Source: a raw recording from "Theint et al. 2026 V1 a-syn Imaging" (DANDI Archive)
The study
Thy1-jRGECO1a mice were injected in primary visual cortex (V1) with alpha-synuclein pre-formed fibrils, which seed aggregates, or a control solution, then imaged awake through a cranial window over the following months, to study spontaneous and visually evoked activity.

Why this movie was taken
It is one of many recordings, not chosen for what it shows. Mouse 909, awake and head-fixed, 3 months after injection; the file does not say which injection. Two-photon imaging of upper-layer V1. jRGECO1a brightens in neurons and their processes when they fire; it does not report aggregates. Left: fluorescence. Right: dF/F over each pixel's 30th percentile in this clip, black 0% to white +86%; faint flickering grain is photon noise. By protocol, gratings in one of 8 directions were shown to the opposite eye for 1 s, with 3 s of gray between; onsets and directions are not in the file. Excerpt: raw frames 396-995 of 1500 at 10 Hz, 4 averaged per frame (0.4 s), 0-59.6 s. Frames rigidly aligned, cropped, smoothed; depth motion and bleaching uncorrected. Pixels 1.1 µm. View may be rotated or mirrored.

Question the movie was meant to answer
Which neurons change in fluorescence while gratings are shown, when, and by how much?

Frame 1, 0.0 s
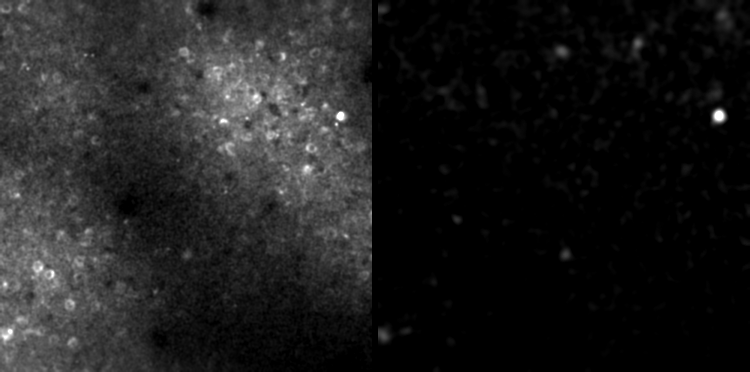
These are upper-layer V1 neurons, probably mostly pyramidal cells given the Thy1 promoter, embedded in a mesh of labelled dendrites and axons. Many somata appear as rings because jRGECO1a, which carries a nuclear export signal in this mouse line, fills the cytoplasm and largely spares the nucleus; the haze between them is neuropil. Small dark gaps are probably vessels or unlabelled cells, and the broad dim band may lie beneath a surface vessel, so silence there is weak evidence of inactivity.

When a neuron fires, calcium enters through voltage-gated channels and binds the sensor, which brightens quickly. In anesthetized Thy1-jRGECO1a mice, V1 signals then halve in about 0.11-0.18 s [PMC6181368], so a signal lasting a second or more means that firing continued. In mouse V1, many such neurons prefer particular grating directions, but running and arousal also drive them. The recording probes which cells respond, and whether they do so repeatedly, in a cortex that may or may not carry seeded alpha-synuclein.

At this moment the network is mostly quiet. One soma stands at or above the +86% ceiling, consistent with strong firing now or just before, while a few others are faintly raised and neighbouring rings stay near baseline. Such sparse activity is typical of these layers. Without stimulus times, one frame cannot separate a visual response from spontaneous firing.

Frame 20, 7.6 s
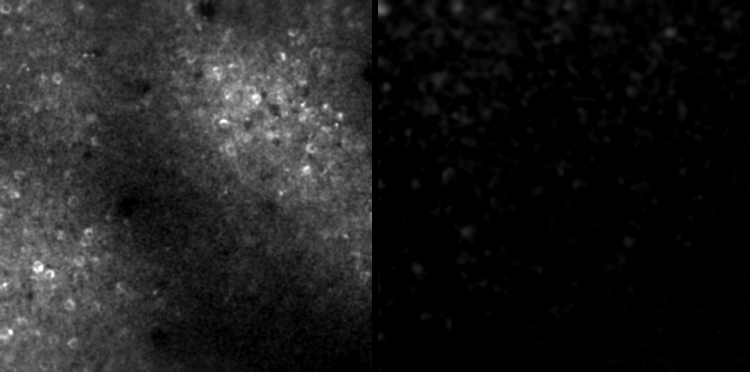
The most active neuron kept firing, or fired in repeated bursts, for about five seconds before falling silent. Its jRGECO1a signal dips to about 60% at 1.6 s, is back at the ceiling from 2.0 to 4.4 s, is fading by 5.2 s and is almost gone by 6.4 s. A single brief burst would have decayed within a few tenths of a second. The activity also outlasts a 1 s grating, so visual drive alone is unlikely to explain it.

Around it, different neurons take turns: several at 1.2 s, one nearby soma near the ceiling at 1.6 s and one in the opposite patch at 2.0 s, a neighbour at 4.0 s. A soma in the well-labelled region, faintly raised at 2.4 s, is raised more clearly at 6.4 s, one 4 s trial later. A soma in the dim band, raised at 0 s, fires again from 3.6 to 5.2 s. Such repeats hint at visual locking but cannot yet establish it.

The neuropil rises by about 10% across the field from 1.2 to 2.8 s and again at 6.8 s, perhaps from shared visual or arousal input, though a small depth shift could mimic it. By 7.6 s the network is nearly quiet.

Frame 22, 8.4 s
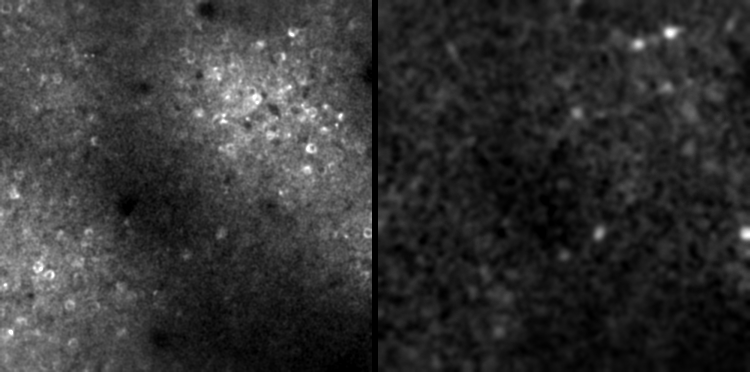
The network probably passes from a lull into a shared surge of activity, because scattered neurons and the neuropil between them brighten together within 0.4 s. At 8.0 s most of the tissue is still at or below baseline and one soma stands out. By 8.4 s that cell has faded, while two neighbouring somata, one at the field's edge and one in the dim band light up strongly, with several others weaker. jRGECO1a in the neuropil pools many dendrites and axons, so a field-wide rise suggests common input, such as a grating onset or a change in arousal. Only a subset of somata respond strongly, as expected if that input is shared but few cells reach vigorous firing.

Brain movement is the main alternative, but the evidence for it is weak. The quiet rings keep their outlines across the jump as well as between other neighbouring moments, and the rise of about 15% scales with the tissue's resting brightness, dim band included; only a small depth shift remains possible. The lull at 7.6-8.0 s comes two trial lengths after the one at the start, so the cycle of gray and gratings could be pacing the network. Whether lulls and cells keep returning on that spacing would test a visual origin.

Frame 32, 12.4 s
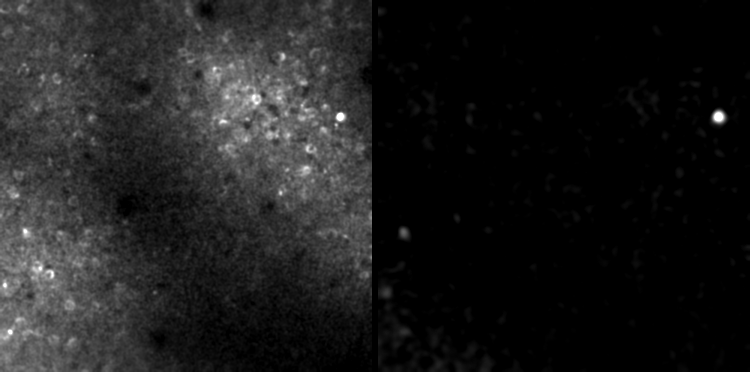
The shared surge broke up into turns by single neurons, and the neuron that dominated the opening seconds is firing strongly again in an otherwise quiet network. Of the neighbouring pair active at 8.4 s, one faded by 9.2 s and the other was weak by 9.6 s, as the neuropil fell. Another soma stood at the ceiling at 10.4 and 10.8 s and faded to almost nothing by 11.6 s, so it fired for roughly a second. This is the cell that was raised at 6.4 s and faintly at 2.4 s: three appearances 4 s apart, exactly the trial spacing, make it a good candidate for a grating-locked response. A further neuropil rise at 10.8 s accompanied its peak.

The edge neuron switched on at 10.8 s and is still at the ceiling at 12.4 s, in the same place and with the same outline as at 0 s. It has therefore returned to prolonged firing after about four seconds of silence. Its neighbours stay dark and unchanged, so a depth shift is a poor explanation.

At 12.4 s the neuropil is at its lowest and the pair and dim-band cell are silent. This lull arrives about 4 s after the one at 7.6-8.0 s, which suggests that shared activity is waxing and waning with the trials, although arousal could still contribute.

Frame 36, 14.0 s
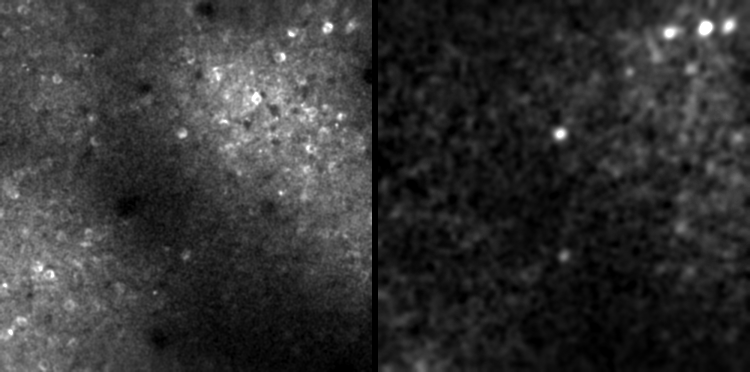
The network has entered another shared surge, in which the neuropil and several neurons brighten together. The edge neuron first ended its firing, its jRGECO1a signal falling from the ceiling at 12.4 s to under half of it at 13.2 s while most of the tissue sat at baseline. By 13.6 s the neuropil rises across the field, most strongly in the well-labelled region, and one large, always visible soma there flashes and is back near its usual brightness by 14.0 s. Recruitment is staggered: of three neighbours in a row, one is at the ceiling and the next is strong at 13.6 s, and all three are strong by 14.0 s. The first of the three also led the 8.4 s surge, so this set is partly repeated rather than new. A soma bordering the dim band joins them as some of the weaker cells fade.

The surge again follows a lull near the end of a 4 s cycle, but it starts about 1 s later after that lull than the 8.4 s surge did. Visual drive with a variable latency, as differently tuned inputs could give, or added arousal would both fit. Most inactive rings keep their outlines, so a large depth shift is unlikely. The neighbours' rings are faint at rest, and probably hold little sensor signal until they fire.

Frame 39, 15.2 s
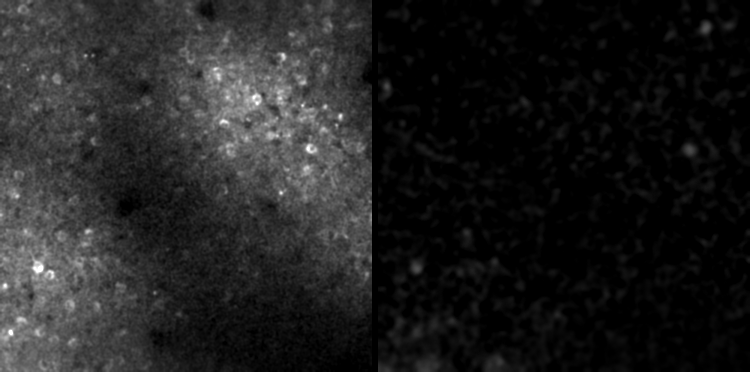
The surge ends and the network returns to near silence, though its neurons do not switch off together. Of the three neighbours in a row, one is almost gone by 14.4 s, another dims steadily, and the middle one stays strong through 14.8 s and is still faintly raised at 15.2 s. The first cell's loss within 0.4 s is what this fast sensor should show when firing simply stops, so the slower fades probably mean that the others fired for longer. The soma bordering the dim band likewise tails off over about 0.8 s.

As these fade, activity passes to different cells. The soma that fired at 6.4 and 10.4 s is weakly raised again at 14.4 s, a third consecutive appearance at 4 s spacing after its faint one at 2.4 s, which strengthens the case for grating-locked drive. One soma in the well-labelled region, also active at 4.0 s, rises modestly at 14.8 s, and another in the opposite patch is weakly raised at 15.2 s.

The neuropil stays about 10% up across the field until 14.8 s, then drops abruptly, even in the dim band. Ring outlines are preserved through the drop, so withdrawal of shared input is more likely than a change of focus.

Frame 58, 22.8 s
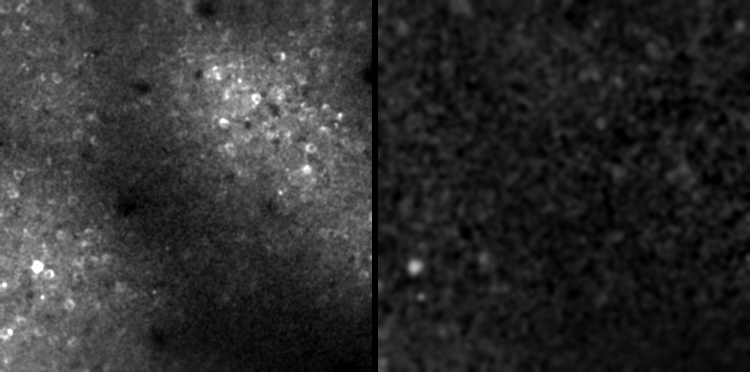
Activity passes between separate groups of neurons, several of which have fired before. Modest neuropil rises at 16.4-16.8 and 19.2 s and a broader one at 21.6-22.0 s alternate with lower moments. At 19.2 s the edge neuron reaches the ceiling and holds it to 20.0 s, its third bout of sustained firing, while two other somata are moderate. The cell that has been following the trial spacing is weakly raised again from 18.4 to 19.2 s.

The dim-band soma fires from 19.6 s, and by 20.4 s four somata along the upper margin of the well-labelled region are strong. They form two close pairs about 100 µm apart, and three of the four took part in earlier surges: one pair are two of the neighbours that fired together at 14.0 s. Most have faded by 21.6 s. They fire while the surrounding neuropil is only weakly raised, so a strong broad input is not required; common tuning or local connections could recruit them. One member was a clear ring throughout, making a depth shift a poor explanation for that cell.

Another close pair fires at 22.0 s. At 22.8 s a bright soma in the opposite patch, also active at 6.8 s, fires while its adjacent neighbour stays near baseline. Repeated cells and recurring lulls favour structured drive, though nothing yet shows which grating, if any, each cell prefers.

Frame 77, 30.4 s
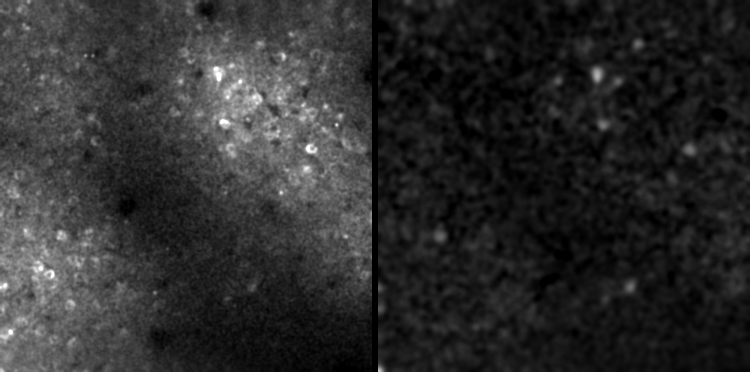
Two shared rises, separated by lulls, bring different neurons into play. At 23.6-24.4 s the dim-band soma and two cells from earlier groups fire, and by 25.2 s almost all is quiet. The neuropil then jumps by more than 10% at 25.6 s, dim band included, and stays up until 26.8 s, when a soma beside a dark gap outside the brightest patch reaches the ceiling. It fades at 27.2 s as the opposite-patch soma of 22.8 s fires again. After another lull at 27.6-28.4 s the neuropil rises by 29.2 s mainly within labelled tissue, with two neighbouring somata strong and others active in the opposite patch, while the deepest part of the dim band stays at baseline. Uniform stray light would not produce this, although a depth shift could contribute. By 30.4 s mostly different somata are active, among them the cell that followed the trial spacing earlier.

The dim-band soma has now fired around 20.0, 24.0 and 28.4 s and been silent between, close to the 4 s trial spacing. The lulls at 24.8-25.2 and 27.6-28.4 s also continue the sequence near 8, 12 and 16 s. Together these make grating-paced activity more likely than arousal alone, though the phase of the stimulus is unknown.

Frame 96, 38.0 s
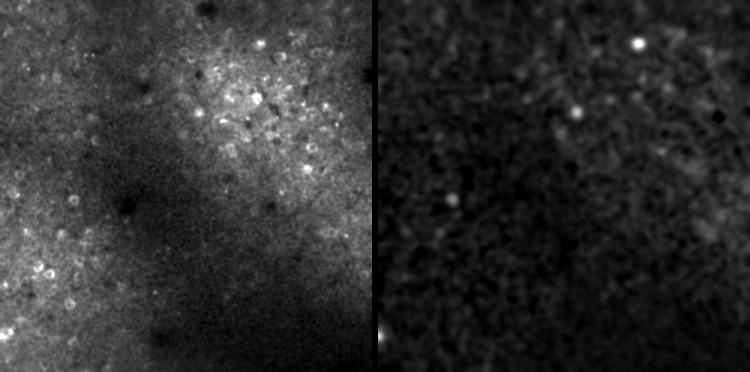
The network alternates between lulls and broad rises, and several neurons fire strongly within and between them. The trial-spaced soma of the well-labelled region peaks at 30.8 s, then the neuropil drops by 31.6 s. In that lull the dim-band soma fires, followed at 32.0 s by a neuron at the ceiling at the edge of the opposite patch and at 32.4 s by one of the cells of the 20.4 s group. The neuropil rises weakly at 32.8 s; at 33.6 s another soma reaches the ceiling and a second stands near it. A rise at 35.6 s is strongest in the well-labelled region, and one at 36.4-36.8 s involves all the labelled tissue and the dim band alike. By 38.0 s the 32.4 s neuron is at the ceiling as a further rise ends.

Different somata take part each time, as expected if tuned cells follow changing directions, but spontaneous turnover could look similar. The lulls at 31.6 and 36.0 s and the earlier ones lie close to 4 s apart, whereas the rises that follow them vary in latency.

The dim-band soma fires at 31.6-32.4 s and again at 34.0-34.4 s. It keeps one outline while a small bright speck nearby stays unchanged, so real firing is more likely than a shift bringing it into focus. Its preference for moments when the neuropil is low suggests drive at another phase of the trial, or inhibition during the broad rises.

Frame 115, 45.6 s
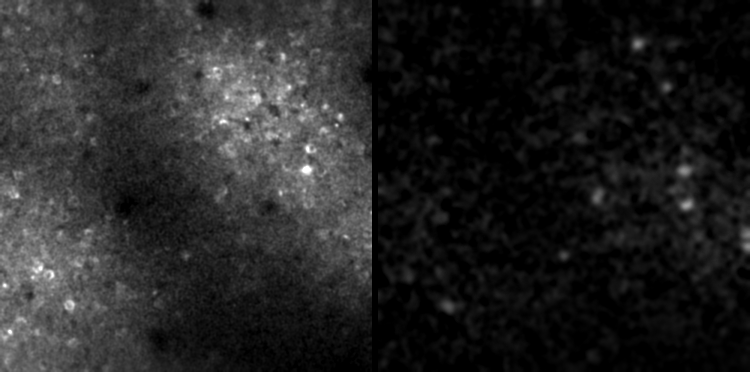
A lull, a burst of activity in three familiar neurons, and then another broad rise at 44.4 s show the same cells being called on again. The neuron at the ceiling at 38.0 s is silent by 39.2 s, fires to nearly the ceiling at 40.0 s, is fading at 40.4 s and returns to the ceiling at 44.4 s. The last two peaks are about one trial apart, and with its earlier ones at 20.4, 24.0 and 32.4 s all fall near the same point of a 4 s cycle; only the 38.0 s peak is off that beat. Grating drive is therefore plausible for this cell, with extra spontaneous or arousal-driven firing.

The edge neuron, which stays slightly below its own baseline at 38.0 s while its neighbours brighten, fires in two bouts at 39.6-40.0 and 40.8-41.2 s. The dim-band soma fires at 39.6, 41.2 and 45.2 s. All three are active while the surrounding neuropil is at its lowest, so that darkness does not mean silence.

The neuropil is low from 39.6 to 40.8 s and again at 43.6-44.0 s, again about 4 s apart, with a modest rise at 42.8 s between them. By 45.6 s the 44.4 s neuron is fading, one soma weakly raised during the surge has strengthened, and its neighbours and an edge cell have joined it.

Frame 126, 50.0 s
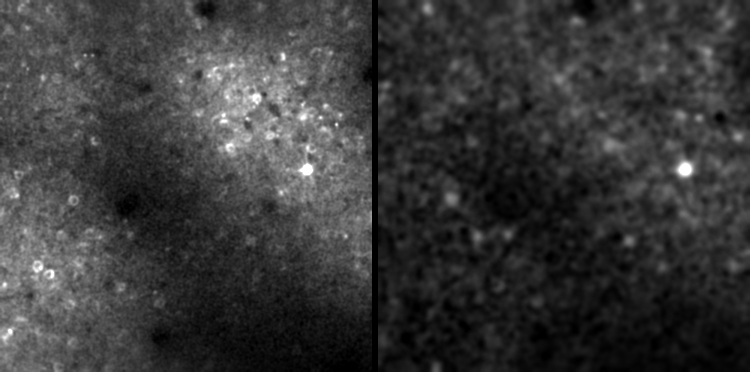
A broad rise at 46.8 s, a deep lull and a second broad rise follow one another, and the edge neuron fires across the first transition. The 46.8 s rise brings somata in both patches and bordering the dim band. The edge neuron, at the margin of the well-labelled region, starts then, peaks at 47.6 s and is fading at 48.0 s. This is its fifth bout since the start, and like several others it begins as a shared rise ends. The whole field, dim band included, then falls to its lowest level at 48.4 s, about 12% below baseline. This is too uniform to be read as silence alone, though it comes at the point of the 4 s cycle where lulls have recurred.

From 48.8 s the neuropil rises again, with a pair of neighbouring somata at 49.2 s. At 50.0 s the pair is weaker, and a neuron moderately raised at 45.6 s reaches the ceiling, so it probably fired again. In the well-labelled region the rise reaches about 20%, roughly twice that in the dim band, as expected if labelled processes there are carrying it.

The edge neuron is back at its own baseline at 50.0 s and does not join the rise. Its small neighbours and the nearby ring look unchanged, so it has probably just stopped firing. The new rise begins about 4.4 s after the one at 44.4 s, close to one trial.

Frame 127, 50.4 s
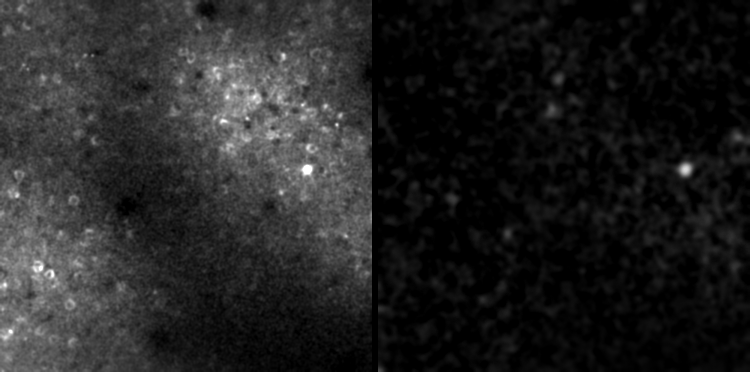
The broad rise ends within 0.4 s, leaving one neuron as the only strongly raised cell. Its jRGECO1a signal has slipped to about four fifths of the ceiling, as expected if firing has slowed, although clipping at 50.0 s hides how far it fell. Since this sensor can lose half its signal in under 0.2 s, the cell probably fired on into this frame. It stands out in the raw fluorescence at both moments, so its activity is probably real.

The neuropil falls to about baseline almost everywhere. A drop this fast is within the sensor's reach when many processes stop together, and in other mouse V1 the neuropil responds to gratings reliably and coherently across the cortical surface [PMC5519560]. Most rings hold their outlines through the drop, which argues against a large depth shift, though a small one cannot be excluded. One bright soma in the well-labelled region dims with the neuropil, as it would when firing stops. Two somata bordering that region are now weakly raised, so activity is again passing to other cells. A single rise this brief is weak evidence on its own; its place in a recurring sequence of rises and lulls matters more.

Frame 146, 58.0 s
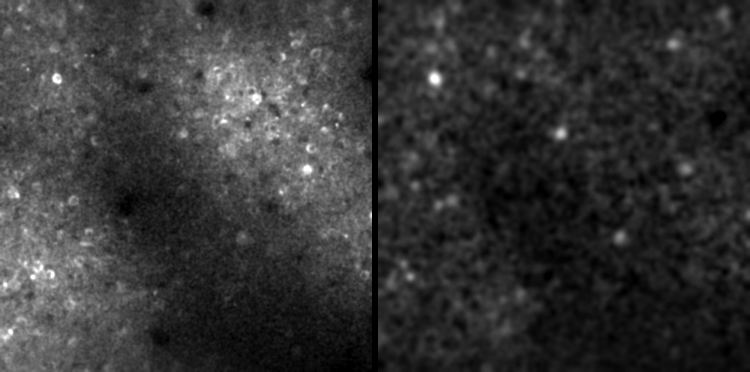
Three broad rises separated by lulls each bring their own set of strong neurons. The neuron that stood out at 50.4 s is back near baseline by 51.6 s, and is modestly raised again at 52.8 and 58.0 s. At 52.4 s the neuropil rises with two strong somata in the well-labelled region, joined at 52.8 s by others and by a soma bordering the dim band. The tissue then stays mostly at baseline until a brief rise at 56.4 s, about 8% and gone 0.4 s later, in which a soma near the edge of the well-labelled region fires. At 58.0 s the border soma is strong again, a dim-band soma is raised, and a neuron outside the brightest patch reaches the ceiling.

That last neuron fired: its intense ring far exceeds the background rise, and the same ring is visible at rest in the same place. The border soma, also active at 14.0 s, is faint at rest and seen mainly during these rises, so its focus is less certain. The edge neuron, slightly below its own baseline at 58.0 s, again does not share the rise.

The rises are unevenly spaced, at about 4 s and then 1.6 s. The lulls before them, at 52.0, 55.2-56.0 and 56.8 s, keep closer to the 4 s beat, with 56.4 s as an interruption. Trial-paced input with added arousal would fit.

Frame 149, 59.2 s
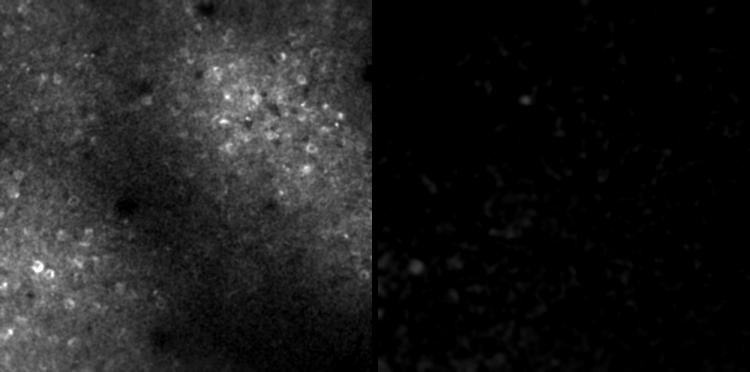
The last broad rise collapses, and its neurons fall silent at different rates. The neuron at the ceiling at 58.0 s is nearly at baseline by 58.4 s, leaving its dim resting ring. That speed fits a brief burst reported by a sensor whose signal can halve in under 0.2 s, and the ring keeps its position and outline throughout, so it stayed in focus. The border soma fades more gradually, through 58.8 s, so its firing probably tailed off rather than stopped.

At 58.8 s the soma beside the dark gap brightens, then weakens. It is hard to see at rest, but this same cell, in the same place, reached the ceiling at 26.8 s and was moderately raised at 14.8, 18.8 and 46.8 s. Those times are all separated by whole multiples of 4 s, so it is better explained by repeated firing, perhaps to gratings, than by a new focal plane.

The neuropil falls by 58.4 s, lingers weakly through 58.8 s, then drops nearly everywhere by 59.2 s, dim band included. One opposite-patch soma remains faintly raised. The drop comes about one trial after the lull at 55.2-56.0 s, continuing the network's recurring 4 s cycle, although the grating onsets themselves remain unknown.

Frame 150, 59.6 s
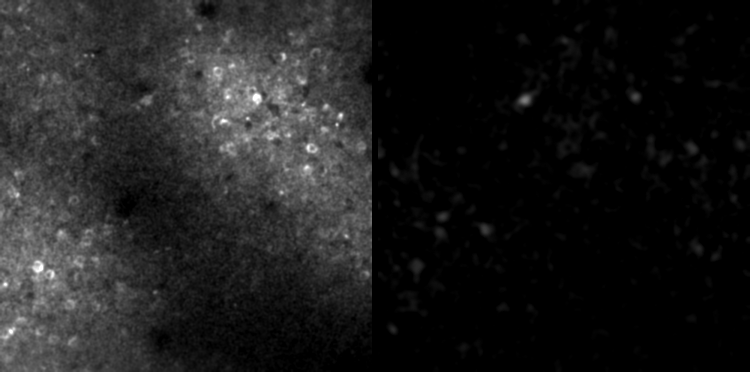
The network stays quiet, with a few scattered neurons weakly raised and no return of the broad neuropil signal. The clearest change is in the soma beside the dark gap that fired at 58.8 s. Its jRGECO1a signal roughly doubles, to nearly half the ceiling, so it has probably fired again. In the raw fluorescence it also shows a short extension. Calcium filling the base of a dendrite could make that visible, and a small speck lay at about the same place when the cell was active at 27.2 s, so a moving focal plane need not be invoked, though it cannot be excluded.

One soma in the well-labelled region brightens modestly, and a few small cells near the opposite patch rise faintly, while that patch's previously raised soma dims, as clearance would predict.

The excerpt ends in the same kind of lull that has returned about every 4 s. Several neurons repeated on that spacing, most clearly the one seen at 6.4, 10.4 and 14.4 s, which makes grating-paced activity likely. Without stimulus times, however, no cell can be matched to a direction or to the grating rather than the gray period, and nothing here bears on alpha-synuclein.

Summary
Upper-layer V1 neurons spend most of the minute near baseline, with small, changing groups firing. Firing admits calcium, jRGECO1a brightens, and the signal fades within tenths of a second once firing stops [PMC6181368], so longer signals mean continued firing. One neuron at the edge of the well-labelled region fired for about five seconds at the start and returned near 11-13, 19-20, 40-41 and 47-48 s. Broad neuropil rises, mostly 8-14% and each with a different mix of strong somata, came in nearly every few seconds, among them 1.2-2.8, 8.4-9.2, 13.6-14.8, 21.6-22.0, 25.6-26.8, 29.2-30.8, 36.4-36.8, 44.4, 48.8-50.0, 52.4-52.8, 56.4 and 58.0 s.

The lulls between them are more regular than the rises: the neuropil is lowest near the same point of almost every 4 s, the trial spacing. In mouse V1, neuropil is known to respond to gratings reliably and coherently [PMC5519560], so visual input probably paces part of this activity, with arousal adding irregular events. Most quiet rings kept their outlines across the jumps, and the rises scaled with resting tissue brightness, so stray light and large focal shifts are unlikely; small depth shifts remain possible.

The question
The movie answers this partly. It shows which neurons brightened and when, and that many did so in step with a 4 s cycle, but not during which gratings. Of 192 active somata, 36 repeated at 4.0 s beyond chance (p<0.01, about 2 expected), against none at 3.6 or 4.4 s. The neuropil did the same, averaging about -2% at its trough and +7% at its peak. In a spontaneous recording of this mouse a month earlier, 7 of 280 somata did so. The clearest single cell fired at 6.4, 10.4, 14.4 s and, less regularly, later. Somata at or within a few percent of the +86% ceiling included the edge neuron in four of its five bouts, others near 2.0, 8.8, 10.4, 14.0, 20.4, 26.8, 32.0, 33.6, 38.0 and 44.4 (one cell), 50.0 and 58.0 s; many rose only modestly. Clipping hides the true peaks. Grating-locked activity is likely, but onset, direction and tuning cannot be assigned to any cell, and seeded alpha-synuclein cannot be assessed.

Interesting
1. One neuron fired in five bouts of about 1 to 6 s, often as the shared neuropil signal fell, and did not join several broad rises. It could follow running or arousal, be suppressed by gratings, or be abnormally excitable. I am confident that it is the same cell and that the bouts are real, but not of their cause. Stimulus times with running and pupil recordings, compared between fibril and control mice, would test this.

2. Four somata in two close pairs fired near 20.4 s while the neuropil was only weakly raised, and one pair had also fired together at 14.0 s. They may share tuning or local connections. I am moderately sure that they were coactive, but two events could be chance. Correlations over the full recording and tuning curves, followed by targeted photostimulation, would test it.

3. The dim-band soma fired mostly when the neuropil was low, often about 4 s apart (near 20.0, 24.0, 28.4 and 31.6 s, then 39.6 s). It may respond to the end of the grating or be inhibited while the rest of the network is driven. I am confident of its firing and only moderately of its timing, because it also fired off that beat. Aligning it to stimulus onsets would settle this.

